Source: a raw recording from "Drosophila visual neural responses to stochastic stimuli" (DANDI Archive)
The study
The authors altered ion channel expression in single cell types of the fruit fly motion-detection circuit to ask how input timing sets the speed tuning of motion detection. Direction-selective T4 (light edges) and T5 (dark edges) cells were imaged by two-photon microscopy in the optic lobe of living flies shown visual stimuli. Tm3 is one of the excitatory inputs to T4.

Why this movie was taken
It is one of many recordings. Its label (T4T5_GC6f_Tm3) suggests a genetic control: Tm3 driver, no manipulation. The fly is female; T4 and T5 express GCaMP6f (brighter when calcium rises), excited at 930 nm. Left panel: fluorescence, fixed contrast. Right panel: dF/F against each pixel's 25th percentile in this clip, dim pixels damped, from -39.0% (black) to +688.9% (white), so no change is nearly black. The clip covers 0 to 59.69 s of a longer recording, 195 frames about 0.31 s apart, each averaging 4 raw frames; times assume 13 Hz (the series header says 3 Hz, taken to be an error). Stimulus content and times, and scale, are not stored. Stored frames appear already motion-corrected, so black margins and jumps may occur; horizontal stripes or uniform flicker are probably stray stimulus light. The view may be rotated or mirrored.

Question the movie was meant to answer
Does calcium signal in T4 and T5 cells change during this stretch of the session, and if so when and where?

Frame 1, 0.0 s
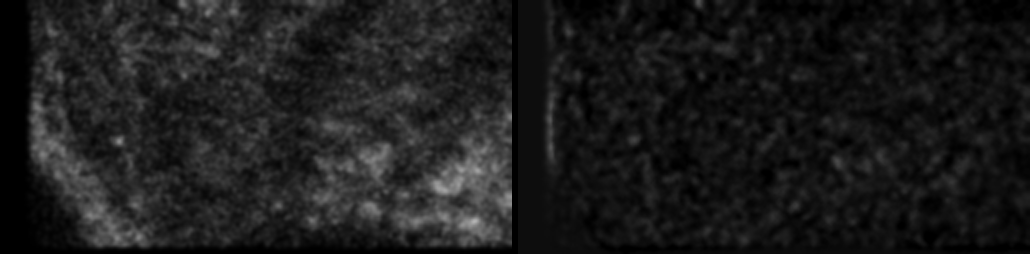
T4 and T5 cells, the fly's first direction-selective neurons for light and dark edges, are close to resting calcium here: dF/F is low and grainy across the tissue, and no compartment stands out. The thin line along the tissue border probably reflects slight misalignment rather than activity.

From other work, T4 dendrites in medulla layer 10 compare inputs arriving from neighbouring points in space. These include fast excitation from Mi1 and Tm3, flanked by slower or inhibitory cells such as Mi9, Mi4, C3 and CT1. T5 does the analogous job in the first lobula layer with Tm1, Tm2, Tm4, Tm9 and CT1. Both send axons to four lobula plate layers, one per preferred direction [PMC7069908]. Motion in that direction depolarises the cell and opens voltage-gated calcium channels, and GCaMP6f brightens.

Resting GCaMP6f is strongest in a curved band at the tissue edge and in clumped patches across the field from it, with dimmer neuropil between. In sister control recordings with a similar view, fibre bundles lie on one side, rounded bright bodies on the other, and parallel bands between them. That is how the lobula plate should look, since T4/T5 cell bodies sit in the cortex beside it [PMC6797552]. So the dim neuropil here is probably lobula plate, full of T4/T5 terminals, and the brightest clumps are probably cell bodies. The edge band may be T4 dendrites in the medulla. Resting brightness also reflects expression and neurite density, so bright patches need not be active. With Tm3 probably unmanipulated, the movie tests when and where normally timed inputs raise calcium.

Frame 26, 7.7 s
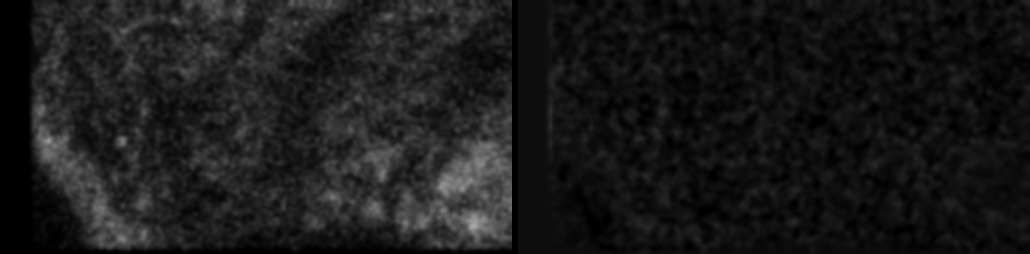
T4 and T5 cells stay near resting calcium through these first 8 s. The clumped, probably neurite-rich patches keep their arrangement and flicker only within the grain, and dF/F shows no rise that holds to one patch or spreads between them.

The line at the tissue border nearly vanishes by 7.7 s without any matching change in the neuropil beside it, which supports the earlier reading that it is misalignment rather than a calcium response.

The quiet suggests that little preferred-direction motion is reaching these cells, perhaps because the screen is blank or static. Null-direction motion is another possibility: other work shows that it evokes little calcium in T4 and T5, since inhibition and mistimed excitation keep the voltage low. Small responses are not excluded, because a change of a few tens of percent would look almost black on this wide dF/F scale.

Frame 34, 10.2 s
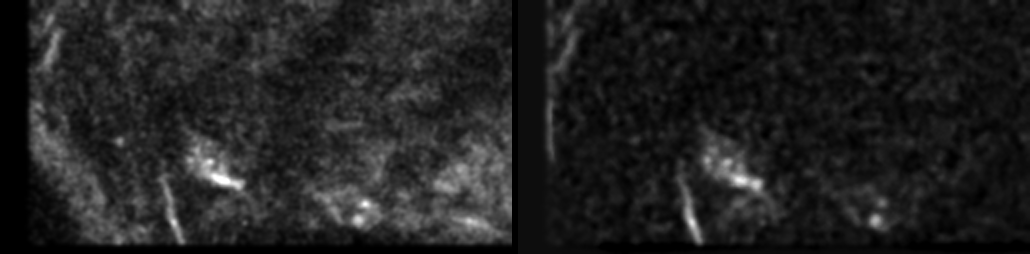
Groups of T4 and T5 cells now leave rest, each on its own schedule. Calcium first rises around 8.0 s in a small patch of formerly dim neuropil. From 8.3 s it also climbs diffusely in a second patch across the field, then in nearby puncta, with a brief rise at the field's margin at 9.2 s. By 10.2 s the broad rise has shrunk to a few puncta, while the first patch has grown and its margin is brightest.

Visual columns map onto these neuropils, so staggered local rises fit preferred-direction motion reaching different columns in turn. Although no stimulus times are stored, the tissue-free corner also brightens slightly from about 8 s, probably because the screen is getting lighter. Four sister control recordings brighten and respond from about the same moment, so a bright edge entering the view, the stimulus T4 prefers, is a good guess. That stray light adds only tens of raw units everywhere and cannot make local rises of several hundred percent.

A thin process beside the first patch is bright at 10.2 s, and another near the tissue border strengthens from 8.9 s. They are probably single neurites filling with calcium, though a small focal shift could also reveal them. The vertical border line still looks like misalignment.

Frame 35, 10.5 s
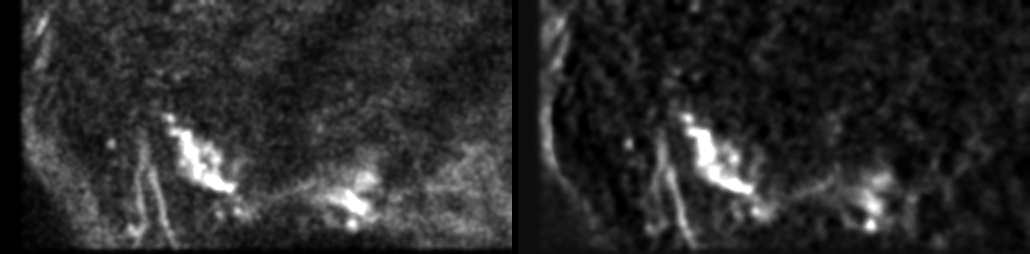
Calcium surges in the first patch of T4/T5 neurites: within one 0.3 s frame its margin goes from a few bright puncta at one end to a near-continuous band, and dF/F reaches the top of the scale. Puncta in the second patch across the field brighten too, and a faint process now runs between the two. GCaMP6f can rise this fast, so a strong, shared depolarisation opening calcium channels is plausible. The patches lie in separate bands of the neuropil, so they could be terminals in two lobula plate layers driven by the same stimulus. Two compartments of the same cells remain possible, and the faint link alone cannot decide.

The tissue also slipped sideways, perhaps because the fly moved. The slip may exaggerate dF/F where bright neurites now overlie dim pixels. Allowing for it, the resting pattern of the edge band and brightest clumps is unchanged, so a real calcium increase probably dominates and the second thin process beside the first patch is probably newly active rather than brought into focus. The border line strengthens with the slip, again favouring misalignment.

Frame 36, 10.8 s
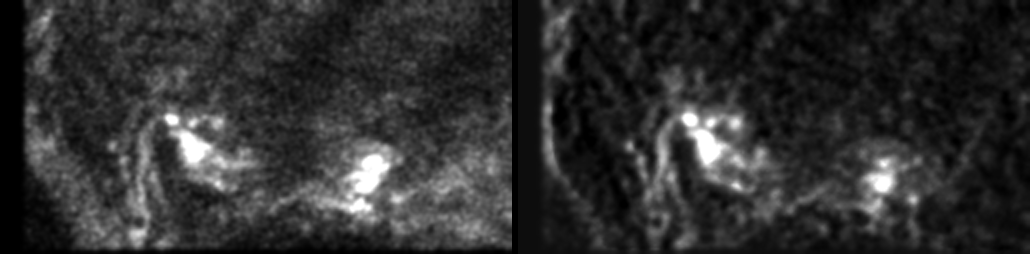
Calcium in the first T4/T5 patch is no longer shared along its margin. The end nearest the thin processes stays at the top of the dF/F scale, while most of the other end falls back within one frame, leaving a faint outline with one bright punctum. Meanwhile the punctum at the active end grows and two more appear beside it. In the patch across the field, the brightest spot enlarges and shifts to neighbouring neurites; its dF/F stays lower, perhaps because its resting fluorescence is higher.

One thin process now arches up to the active end, so it is probably a neurite of the active cells, such as the axon or the cell body fibre, both of which run between T4/T5 dendrites and the lobula plate in other work [PMC6797552].

Both patches thus begin to move the same way through the tissue, as expected if neighbouring columns peak in turn. The second process fades, but the resting pattern of the edge band and brightest clumps is preserved once the slip is allowed for, so a large change of depth is unlikely. GCaMP6f decay still smooths the fall, so the dimming is not a clean measure of calcium clearance.

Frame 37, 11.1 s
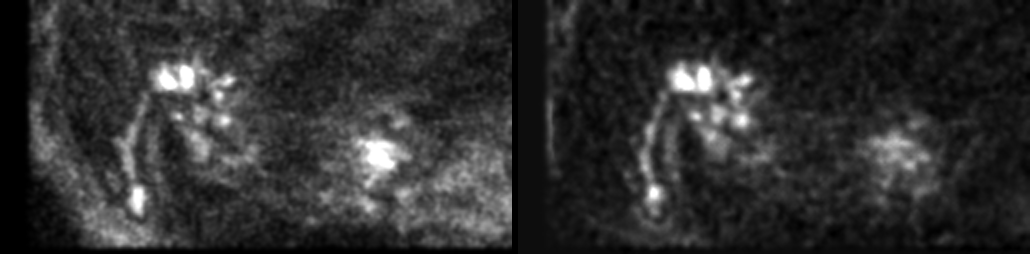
Calcium stays high in the first T4/T5 patch but now sits in separate compartments. The solid mass that was saturated at 10.8 s has dimmed to a faint wedge, two large puncta top the dF/F scale at the end of the arched process, and several smaller puncta stand apart beside them. Discrete active units would fit individual terminals, though I cannot name the cells.

The process itself is brighter and beaded down to a round, bright spot at its far end. That strengthens the idea that it belongs to active cells; the spot may be a varicosity, a small soma or a fibre seen end-on.

Across the field, the second patch falls in dF/F and becomes diffuse, with one focus still bright in raw fluorescence.

The process tip lies well away from the wedge, which stayed put, so simple sideways slip cannot explain this. The edge band and brightest clumps keep their resting pattern, so a depth change is not needed either: activity has most likely moved on to neighbouring neurites. Whether calcium spread along the process remains unproven.

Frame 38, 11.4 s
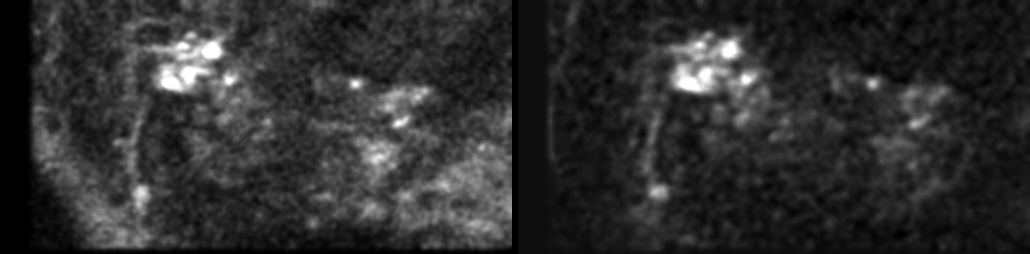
Calcium activity in the T4/T5 neurites moves on to new neighbours. In the first patch the wedge and the puncta nearest it fade, the two large puncta at the process tip stay bright, and a new cluster lights up beyond them, away from the wedge, with one punctum at the top of the dF/F scale. Across the field, the old focus dims while a lone punctum and a small group brighten on the same side.

This parallel shift fits a moving edge crossing neighbouring columns represented in both patches, and the same onward movement occurs in four sister control recordings between about 11 and 14 s. That makes a shared stimulus much likelier than chance activity, although its exact times are not stored. The persistent puncta and the process's end spot barely move, so sideways slip is unlikely.

The arched process dims and loses its link to the puncta, while another fine neurite now leads into the new cluster, probably belonging to newly active cells.

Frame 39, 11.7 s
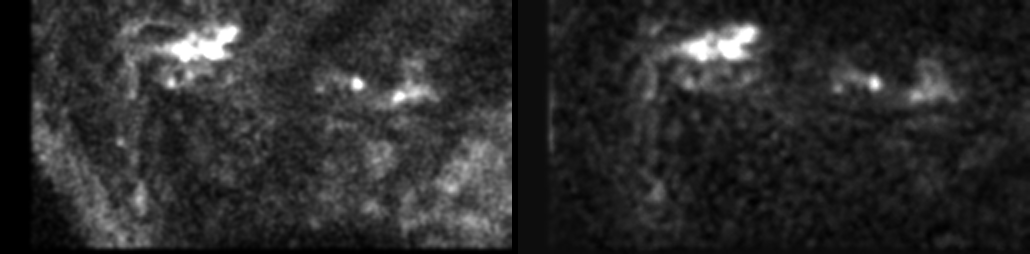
Calcium activity in the first T4/T5 patch completes its handover to the newer cluster. The two large puncta that topped the dF/F scale at 11.4 s fall to faint remnants where they were, while the cluster beyond them fills into two saturated masses that nearly join. The fine neurite still leads into this cluster, supporting the idea that it serves the newly active cells.

Across the field, the lone punctum stays bright and a neighbouring group strengthens, while the weak dF/F signal on the side left behind fades. Activity in both patches thus keeps moving the same way, as expected if an edge were crossing columns represented in both, though that remains a guess without stimulus times.

The lone punctum and the dimmed process's end spot hold position, arguing against sideways slip. The two puncta lose about 60% of their excess fluorescence in 0.3 s, a half-time near 0.2 s. That is quick but within reach of GCaMP6f once excitation has stopped, and the resting pattern of the tissue is unchanged, so a depth shift is not needed to explain the handover.

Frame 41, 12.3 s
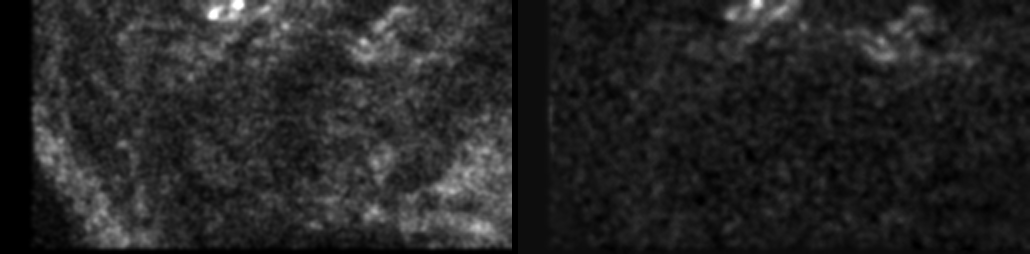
Calcium activity in the T4/T5 neurites keeps travelling and is now leaving the imaged field. In the first patch the two saturated masses dim in place, to a pale copy of the same outline at 12.0 s and almost to rest by 12.3 s. Meanwhile neurites beyond their far end light up, leaving two bright puncta and a short branch at the field's margin.

Across the field, the lone punctum fades by 12.0 s as a row of puncta beyond the old group brightens. By 12.3 s that row dims too, and a set of thin branches beside it is active. Both patches thus shift the same way again, strengthening the idea of an edge crossing columns represented in both, still without stimulus times.

The edge band and the brightest resting patches hold position, so slip is unlikely. The in-place fading fits calcium clearance once the drive passes, and the first process dims along with it, so depth shift now seems less necessary, though not excluded.

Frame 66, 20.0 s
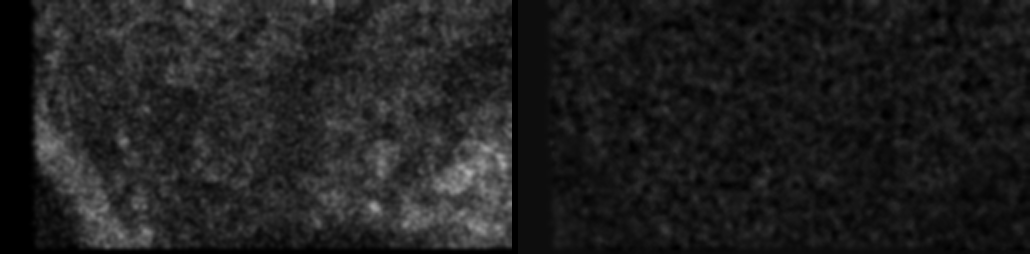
T4 and T5 activity finishes leaving the imaged field, and the cells within it return to resting calcium. The first patch has reached the margin and fades by 12.9 s. The patch across the field continues at 12.6 s as a slanting row of bright branches on the margin, with dF/F near 500%, then slides out and is almost gone by 13.2 s. By 20.0 s dF/F is low throughout. Activity moved out of view, so cells beyond the margin may have stayed active; within the field, drive ended in turn, with pumps and exchangers then removing the calcium.

The tissue-free corner stays about twice as bright as before the episode, from about 13.5 to 20 s, while the cells are silent. This glow is probably stray screen light, so a lit, unmoving screen does not hold T4 and T5 active, as expected of motion detectors. A bright edge that swept past and left the screen light would explain both.

A short process and puncta beside the edge band show briefly at 13.5 s, but bright lines along the tissue border appear with them, so a small shift is likelier than firing. A faint spot at the field's margin around 16.0 s is too weak and brief to call a second response.

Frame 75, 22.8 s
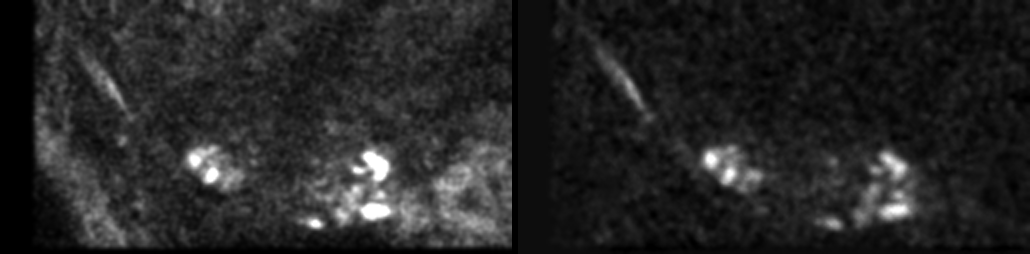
T4 and T5 cells stay at resting calcium until about 22 s, then fire a second strong episode. At 22.2 s there is at most a faint spot. By 22.5 s, one 0.3 s frame later, a cluster in the dim neuropil, a straight process near the edge band and a row of puncta along the tissue border are all bright. By 22.8 s the cluster has strengthened, and in the distant group activity has moved inward from that row, with puncta nearer the middle of the neuropil now at the top of the dF/F scale. The start is far more abrupt than at 8.0 s.

A faint trail continues from the straight process toward the cluster, so it is probably a neurite of the active cells. Paired activity in two separate bands, now seen twice, favours shared column input to two lobula plate layers or linked compartments of the same cells.

The edge band does not dim, so focus is steady, and the surrounding neuropil stays quiet. The glow in the tissue-free corner, probably screen light, falls by about a third between 20 and 22 s. The screen is therefore probably darkening, and a dark edge, which T5 prefers, is a likely cause. Four sister control recordings darken and respond in the same few seconds, so this is not a one-off.

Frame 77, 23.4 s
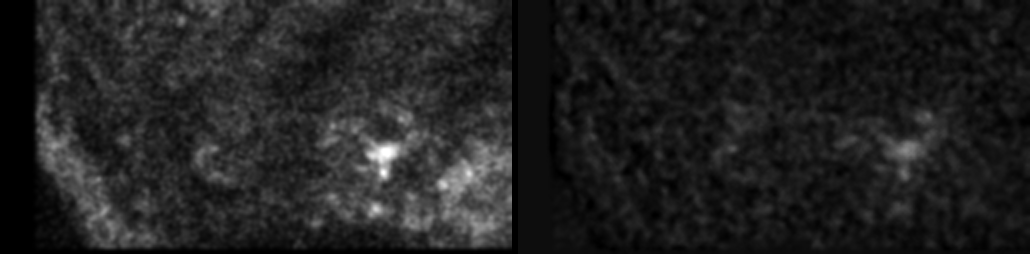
T4 and T5 cells are already shutting this second episode down, but not in step. The cluster in the dim neuropil falls from strong dF/F to a weak remnant by 23.1 s and a faint crescent by 23.4 s, and the straight process fades with it, supporting the idea that they belong to the same cells. In the distant group, the far punctum disappears and the neighbouring mass shrinks, while the mass farther into the neuropil spreads into a branched shape at 23.1 s before dimming in place.

The distant group has thus shifted steadily away from the tissue border, in the same sense as activity moved between 10.5 and 12.3 s, so neighbouring columns were probably driven in turn. The two regions share an onset but not a time course; partly different cells, or compartments clearing calcium at different rates, could explain this. The resting structures keep their brightness and pattern, so falling drive and calcium clearance are enough to explain the dimming.

This episode is shorter than the first, and activity fades before it reaches the field's margin. A faster or briefer stimulus, or fewer cells responding strongly, could explain that.

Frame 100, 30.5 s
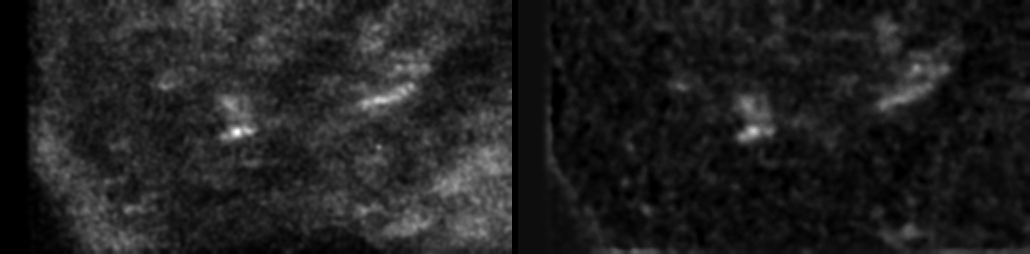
T4 and T5 cells finish the second episode and start a third, which recruits mostly different neurites. The last active mass shrinks to a crescent by 24.6 s and is close to rest by 25.8 s. A cluster near the field's margin then flickers on at 25.8 s, is almost gone by 26.5 s, and returns wider by 27.1 s as a straight process well across the field faintly appears. From 28.6 s the process strengthens and neurites deeper in the neuropil brighten while the cluster fades by 29.5 s; both deeper sites remain active at 30.5 s, with peaks above 500%.

Recruitment takes about 5 s, so it resembles the staggered first episode more than the abrupt second. Successive recruitment would fit slow motion crossing columns outside those driven before, still a guess. It happens while the tissue-free corner is at or near its darkest, so a brightening screen cannot be the drive; the tail of a darkening stimulus or spontaneous activity are both possible. Two separated active sites recur, which again favours shared column input or linked compartments.

At 30.5 s the edge band and brightest clumps blur and lose their usual pattern, so focus probably shifted and dF/F then is uncertain. The rises through 30.2 s came with those structures steady, so they are probably real calcium.

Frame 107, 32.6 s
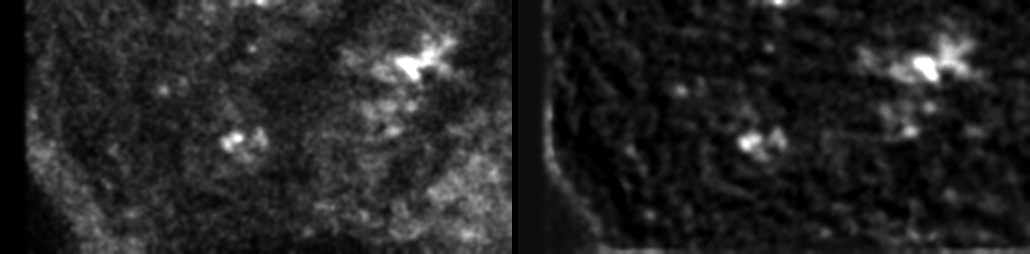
T4 and T5 cells do not end the third episode but intensify it. The streak-like process of 30.5 s was already a row of beads at 30.2 s and is one again by 31.1 s as the edge band and brightest clumps sharpen, so that change is a passing loss of focus rather than a new response. The deeper cluster peaks at about 30.8 s, both groups dim until 31.4 s, and then calcium surges in the group along the former process: by 32.0 s about four times as much of it is strongly active. The deeper cluster recovers more modestly.

By 32.6 s the far group's brightest mass has grown and a branched set of neighbours has joined it, while puncta on its other side fade. In the deeper cluster, activity spreads to an adjoining punctum as a lone punctum nearby dims, and a new spot lights at the field's margin. Recruitment on one side with fading on the other again fits motion crossing columns.

Sister control recordings also begin to brighten and respond near 32 s, so this surge may answer a new bright stimulus rather than prolong the old one. The border line strengthens as the tissue slips, so misalignment may distort dF/F and hides the corner glow here, but raw fluorescence also climbs in separated foci, favouring real calcium entry.

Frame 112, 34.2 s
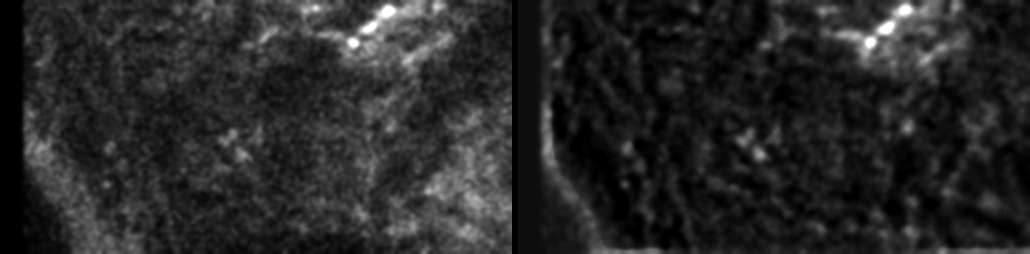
T4 and T5 cells hold the third episode for about a second, then hand it abruptly to other neurites. Until 33.5 s the brightest mass stays near the top of the dF/F scale and the branched neighbours strengthen, so drive probably continues there. The smaller puncta beside them and the deeper cluster meanwhile dim unevenly in place, as calcium clearance would produce.

At 33.8 s the mass weakens and finer neurites brighten between it and the field's margin. By 34.2 s a line of three intense puncta lies there, with a thin process leading in, while the mass has gone and the deeper cluster is a remnant. The beads are probably varicosities or terminals of newly active cells.

They do not lie on the side recruited at 32.6 s, which weakens my simple moving-edge reading. The lone punctum and deeper remnants hold position, arguing against slip, but the sudden swap to sharper structures makes a depth change a likely contributor.

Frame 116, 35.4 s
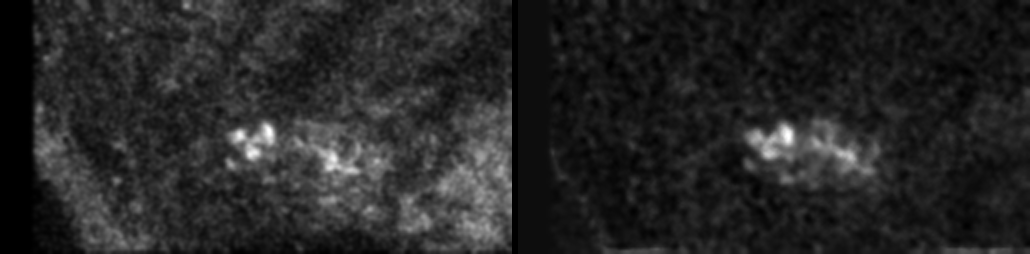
T4 and T5 cells carry this activity away from the field's margin and back into the neuropil. The three intense puncta dim sharply by 34.5 s, leaving a dull branch and a diffuse patch on their inner side. Active neurites lie a little deeper at 34.8 s and are nearly silent at 35.1 s, just as a deeper cluster starts to light. By 35.4 s that cluster is strongly active and a branched set beside it is bright.

The cluster roughly matches the deeper cluster's remnant puncta of 34.2 s once the tissue's sideways return is allowed for, so some of the same neurites were probably driven again.

The tissue settled from 34.5 s while the edge band and brightest clumps held steady, so the final rise is probably real calcium entry. The same settling suggests displacement exaggerated the beads at 34.2 s. Activity now travels inward from the margin, opposite to the outward sweeps at 10.5-12.3 and 22.5-23.4 s. It also lies largely between the two bands that were active then, so probably in different lobula plate layers. Because each layer holds cells preferring one direction [PMC7069908], reversed motion would explain both changes. Sister control recordings show the same inward movement at this time.

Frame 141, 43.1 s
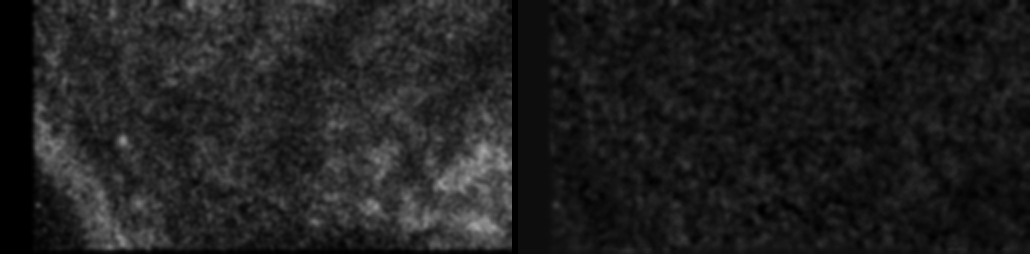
T4 and T5 cells carry the third episode to a last broad peak, then return to rest everywhere. At 35.7 s the cluster and branched set of 35.4 s give way to a wide field of puncta and short branches a little deeper still, covering more neuropil than at any earlier moment of this episode. By 36.0 s activity has moved on toward the tissue border and dimmed, with a thin process lit beside it. At 36.3 s only a weak row and that process remain, and by 36.6 s the puncta are in the grain.

Activity therefore kept travelling inward from the margin and died out as it neared the border of the neuropil. That fits an edge crossing the last columns represented here, after which calcium channels closed and pumps and exchangers cleared what had entered. The thin process lies where one lit beside the first patch at 10.2 s, so the same fibre, or a close neighbour, was probably driven again.

Nothing returns through 43.1 s, although the tissue-free corner stays about as bright as after the first episode. If that glow is screen light, a lit but unmoving screen again leaves the cells quiet. A small punctum near the edge band is visible in raw fluorescence without a matching dF/F rise, so it is probably a resting structure. The resting structures stay sharp, so loss of focus is unlikely to explain the silence.

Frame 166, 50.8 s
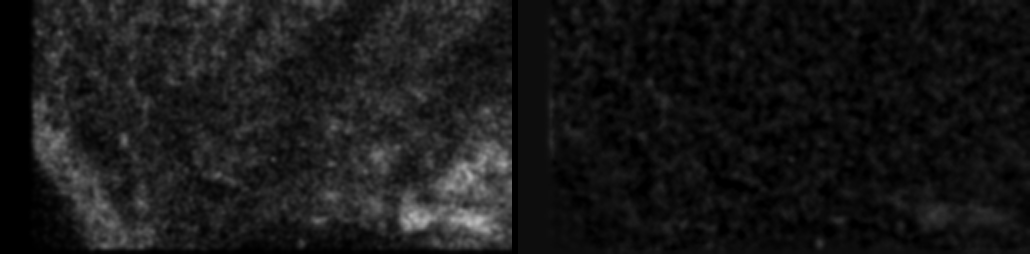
T4 and T5 cells stay at rest until 46 s, then respond briefly in two places, one after the other. At 46.2-46.5 s a small cluster at the field's margin rises to nearly 700% dF/F and is almost gone by 46.8 s. At 48.0-48.3 s calcium is high in a punctum with a thin tapering process near the opposite border of the neuropil, and moderately raised in a compact, sharply bounded unit beside it.

The punctum returns to rest by 49.2 s, while the unit decays more slowly and remains slightly above baseline at 50.8 s. Its round outline, paler centre and place among the brightest clumps suggest a cell body, where the nucleus dims the middle; a larger compartment, with less membrane for its volume, would clear calcium more slowly.

The glow in the tissue-free corner, probably screen light, falls through these seconds, which also accounts for the darker neuropil after 48.3 s; the resting pattern stays sharp, so a depth change is not needed. A darkening screen would suit T5. The step from margin to opposite border could be an edge crossing the field with few cells responding between, a guess from two sites only; sister control recordings show activity moving the same way at 45-49 s.

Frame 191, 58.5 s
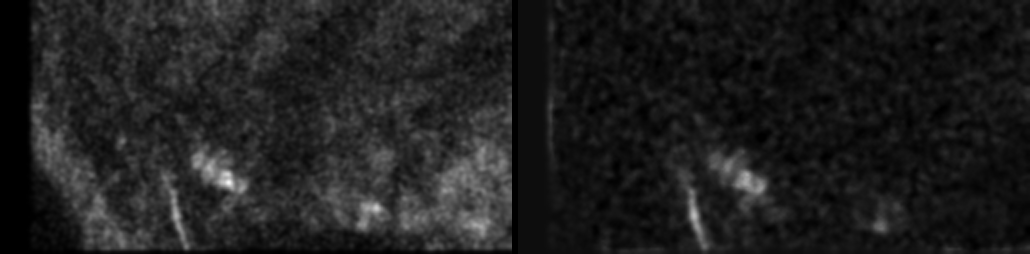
T4 and T5 cells clear the last of the previous response, rest for several seconds, then start a new strong episode. The compact unit's residual signal fades into the grain by about 53 s, and no compartment stands out through 57.8 s. A process and a cluster in the dim neuropil are just visible at 58.2 s. By 58.5 s calcium is several-fold above rest in a banded cluster and in the straight process beside it, and a small patch across the field rises more weakly.

Most of this rise took a single 0.3 s frame. Cluster and process lie where they did at 10.2 s in the first episode, and not where the second episode's process lay. The same neurites were therefore probably driven again by a similar stimulus. The process is probably an active fibre of those cells, although its link to the cluster is not visible. The bands could be neighbouring terminals driven together, and the distant patch again favours shared input or linked compartments.

The resting structures keep their brightness and pattern, so focus is steady. The tissue-free corner and the neuropil begin to brighten again from about 57 s, and sister control recordings do the same, so renewed screen brightening, perhaps another bright edge, is the likeliest cause.

